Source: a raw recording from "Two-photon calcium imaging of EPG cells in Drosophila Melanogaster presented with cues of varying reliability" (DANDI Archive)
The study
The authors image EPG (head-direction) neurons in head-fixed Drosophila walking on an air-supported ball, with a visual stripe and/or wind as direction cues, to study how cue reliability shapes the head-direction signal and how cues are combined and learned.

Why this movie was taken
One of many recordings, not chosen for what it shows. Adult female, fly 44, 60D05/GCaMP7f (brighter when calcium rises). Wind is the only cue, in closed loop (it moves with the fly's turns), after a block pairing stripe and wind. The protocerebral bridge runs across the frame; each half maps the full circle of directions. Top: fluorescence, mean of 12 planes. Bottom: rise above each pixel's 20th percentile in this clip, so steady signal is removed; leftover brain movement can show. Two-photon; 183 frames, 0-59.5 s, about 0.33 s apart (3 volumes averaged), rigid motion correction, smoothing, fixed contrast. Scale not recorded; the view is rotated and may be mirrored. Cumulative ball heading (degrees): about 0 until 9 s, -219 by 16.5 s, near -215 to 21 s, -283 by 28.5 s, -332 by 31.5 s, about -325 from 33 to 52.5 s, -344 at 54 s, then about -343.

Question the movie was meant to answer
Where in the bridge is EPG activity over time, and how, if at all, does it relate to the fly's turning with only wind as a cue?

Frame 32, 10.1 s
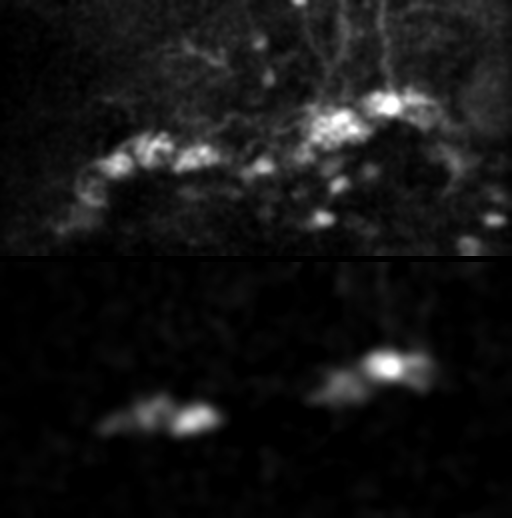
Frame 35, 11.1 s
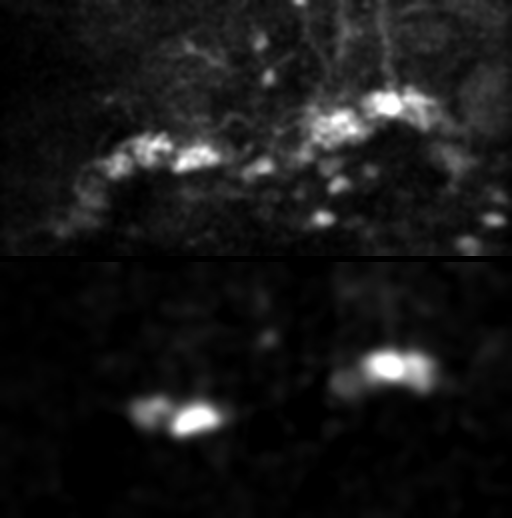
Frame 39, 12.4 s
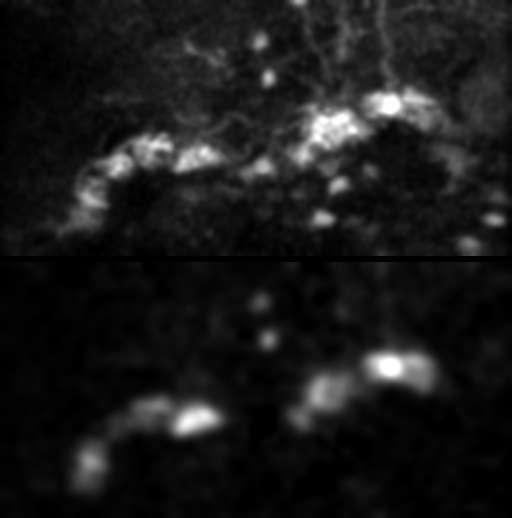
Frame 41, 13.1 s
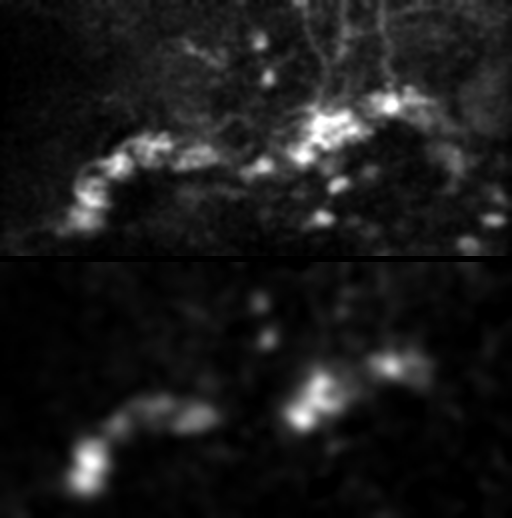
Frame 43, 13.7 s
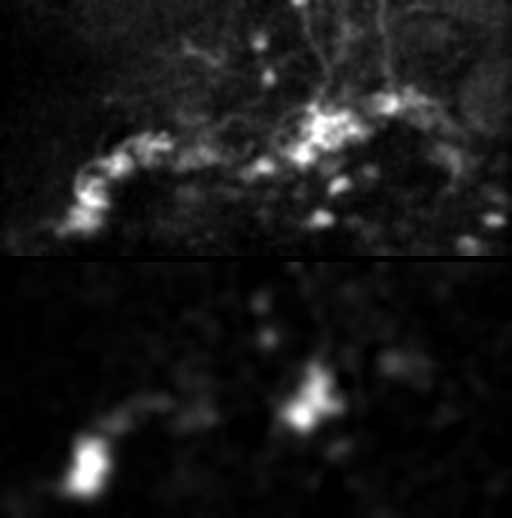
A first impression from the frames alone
The heading bump leans with the turn, then relocates three to four glomeruli in the opposite direction while the turn continues. In the frames, the bump at 11.1 s shows a leading-side gain and a trailing-side loss in both halves, the direction noted for this turn sign in a stripe recording of the same fly. From 11.8 s neurons on the trailing side are recruited instead. Both zones coexist at 12.4 s, and by 13.7 s the second zone has taken over and the old peaks are almost gone. Ball heading keeps changing in one direction throughout. Established knowledge: PEN input should push the bump in a direction set by turn sign, so it should not alone produce this reversal. Inference: a second input, such as wind from a new angle or a learned or preferred state, overrode the velocity drive. The old peaks fade in place while the new ones grow in place, but weak activity in the glomeruli between them means a very fast sweep is not excluded at three averaged volumes per frame.

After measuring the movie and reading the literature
Fly compass once moved against the turn
In one recorded turn with only wind as a guide, a fly's internal compass activity followed the turn too weakly, then shifted the opposite way round its circular map, ending near the position the turn called for; why is untested.

The tests that would settle the cause (wind nozzle angle, 50 Hz ball yaw, unaveraged volumes, turns in darkness) could not be run here, and the event was seen once.

EPG neurons carry the fly's compass: a bump of activity in each half of the bridge, each half being a full circle whose ends meet. As the fly turns (9-11 s) the bump leans in the leading direction, but only about 23 deg for about 56 deg of turn. From 11.8 s neurons on the trailing side light up while the old peaks fade; by 13.7 s the new zone dominates. Glomeruli on the leading route stay dark, though they are bright when the bump crosses them in the same fly's stripe movie. So the first reader's observation stands.

It occurs in the one run of large turning in this clip and in none of 16 in four other movies. Fly 33's wind movie has large shifts with little turning, but its ring fit is poor.

"Three to four glomeruli the opposite way" is, on a ring, about five the right way. Decoded with stripe templates, the net move is about 144 deg backwards, equal to 216 forwards (191 and 240 from single halves), for a ball turn of about 211. The offset was -41 deg before, about 180 at 13-14 s, -53 when settled and -65 to -74 later. The bump then followed the next turn normally. The lag and the final agreement are seen; correction, and wind as its source, are inferred.

Several measurements oppose that reading. Agreement is modulo 360 and about one in six by chance. The bump's own net winding was about zero. On first landing it was about 180 deg off, worse than before. The left half alone settles 43 deg from its earlier offset. Decoder error is 20 deg median, 55 at the 90th percentile. A smaller trailing-side shift occurs with no net turn at 3.3-5 s. A jump unrelated to heading thus remains a serious rival.

Averaging matters: at 0.33 s per frame, a half-second trailing sweep would look much like the observed cross-fade, and sliding-window residuals overlap ordinary shifts, so jump versus flow is open. The mean of 12 planes cannot move signal along the bridge. The clip was picked for most turning among three stretches, so it gives no rate.

The nearest opened paper models rings that jump when pulled from beyond about 90 deg. What is left as new is one natural instance during a wind-only turn. The source passages read do not describe it.

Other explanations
(a) Jump to a learned, preferred or arbitrary state not set by heading: about 0.25. For: trailing-side shift at 3.3-5 s with no net turn; zero net winding; about 180 deg error on first landing; shifts with little turning in fly 33, uncertain. Against: offset returns near its earlier value, and the bump then tracks the next turn.
(b) Brief counter-turn between heading samples, or heading-log error: about 0.1. Against a plain sign error: the later turn here and the stripe turns move the bump the normal way. Not otherwise tested.
(c) Fast leading-way sweep hidden by averaging: about 0.1. For: correct net displacement, and a simulated 0.1 s sweep leaves residuals of only 0.02-0.03. Against: leading-gap bins at or below 0.10; simulated sweeps of 0.5 s leave about 0.10-0.17 against an observed maximum of about 0.054, and 0.1 s is far faster than the turn.
(d) Wind front-back ambiguity, the sensed left-right difference reversing as wind passes the side: about 0.1; untested.
(e) Brain motion or display artefact: under 0.02.
Route, separate from cause: rapid trailing flow of about 0.5 s gives simulated residuals 0.036-0.071, so jump versus flow is unresolved. The simulated bump shape fits the measured profiles only roughly (rms 0.1-0.2).

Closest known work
Nearest opened: PMC9286743 (passages). Ring-attractor model: for a distant stimulus a new bump emerges before the old one disappears, while nearer stimuli shift it smoothly; change-over near 90 deg, said to match Kim et al. 2017. Same: cross-fade-like change over a large angle. Differs: imposed stimulus with zero velocity. Left as possibly new: one such transition during a natural turn in closed-loop wind, by the side opposite to the turn.
PMC5440168 (opened, passages): E-PG bump tracks turns in darkness with drift and larger slow shifts; says cue jumps can reset the bump, citing others. Differs: no wind, no opposite-way move in the passages read.
PMC12321575 (opened): the source; tests 120 deg cue shifts; no single-turn reversal in what was read.
PMC10060160 (abstract only): mouse head-direction population during drift and reorientation.
Could not be opened: PMC7507644 (Okubo 2020), PMC4704792, PMC7753972, PMC6320684. Kim et al. 2017 is known here only as cited.

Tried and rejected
Second zone as a wrong heading: not needed, because ring closure puts it near the expected one. Hidden leading-side passage: disfavoured by dark gap bins. Cross-fade residual as proof of a jump: rejected, since a half-second trailing sweep can look alike and sliding-window residuals overlap ordinary shifts. Reading the return to the start position as one completed circuit of the bump: rejected on review, because its own net winding is about zero. The observed 10-90% time of 2.8 s is inflated by a slow tail. Bins are evenly spaced, not true glomeruli. Stripe-to-wind registration needed an 18 px shift, so depth or field may differ. One script failed and was rerun.

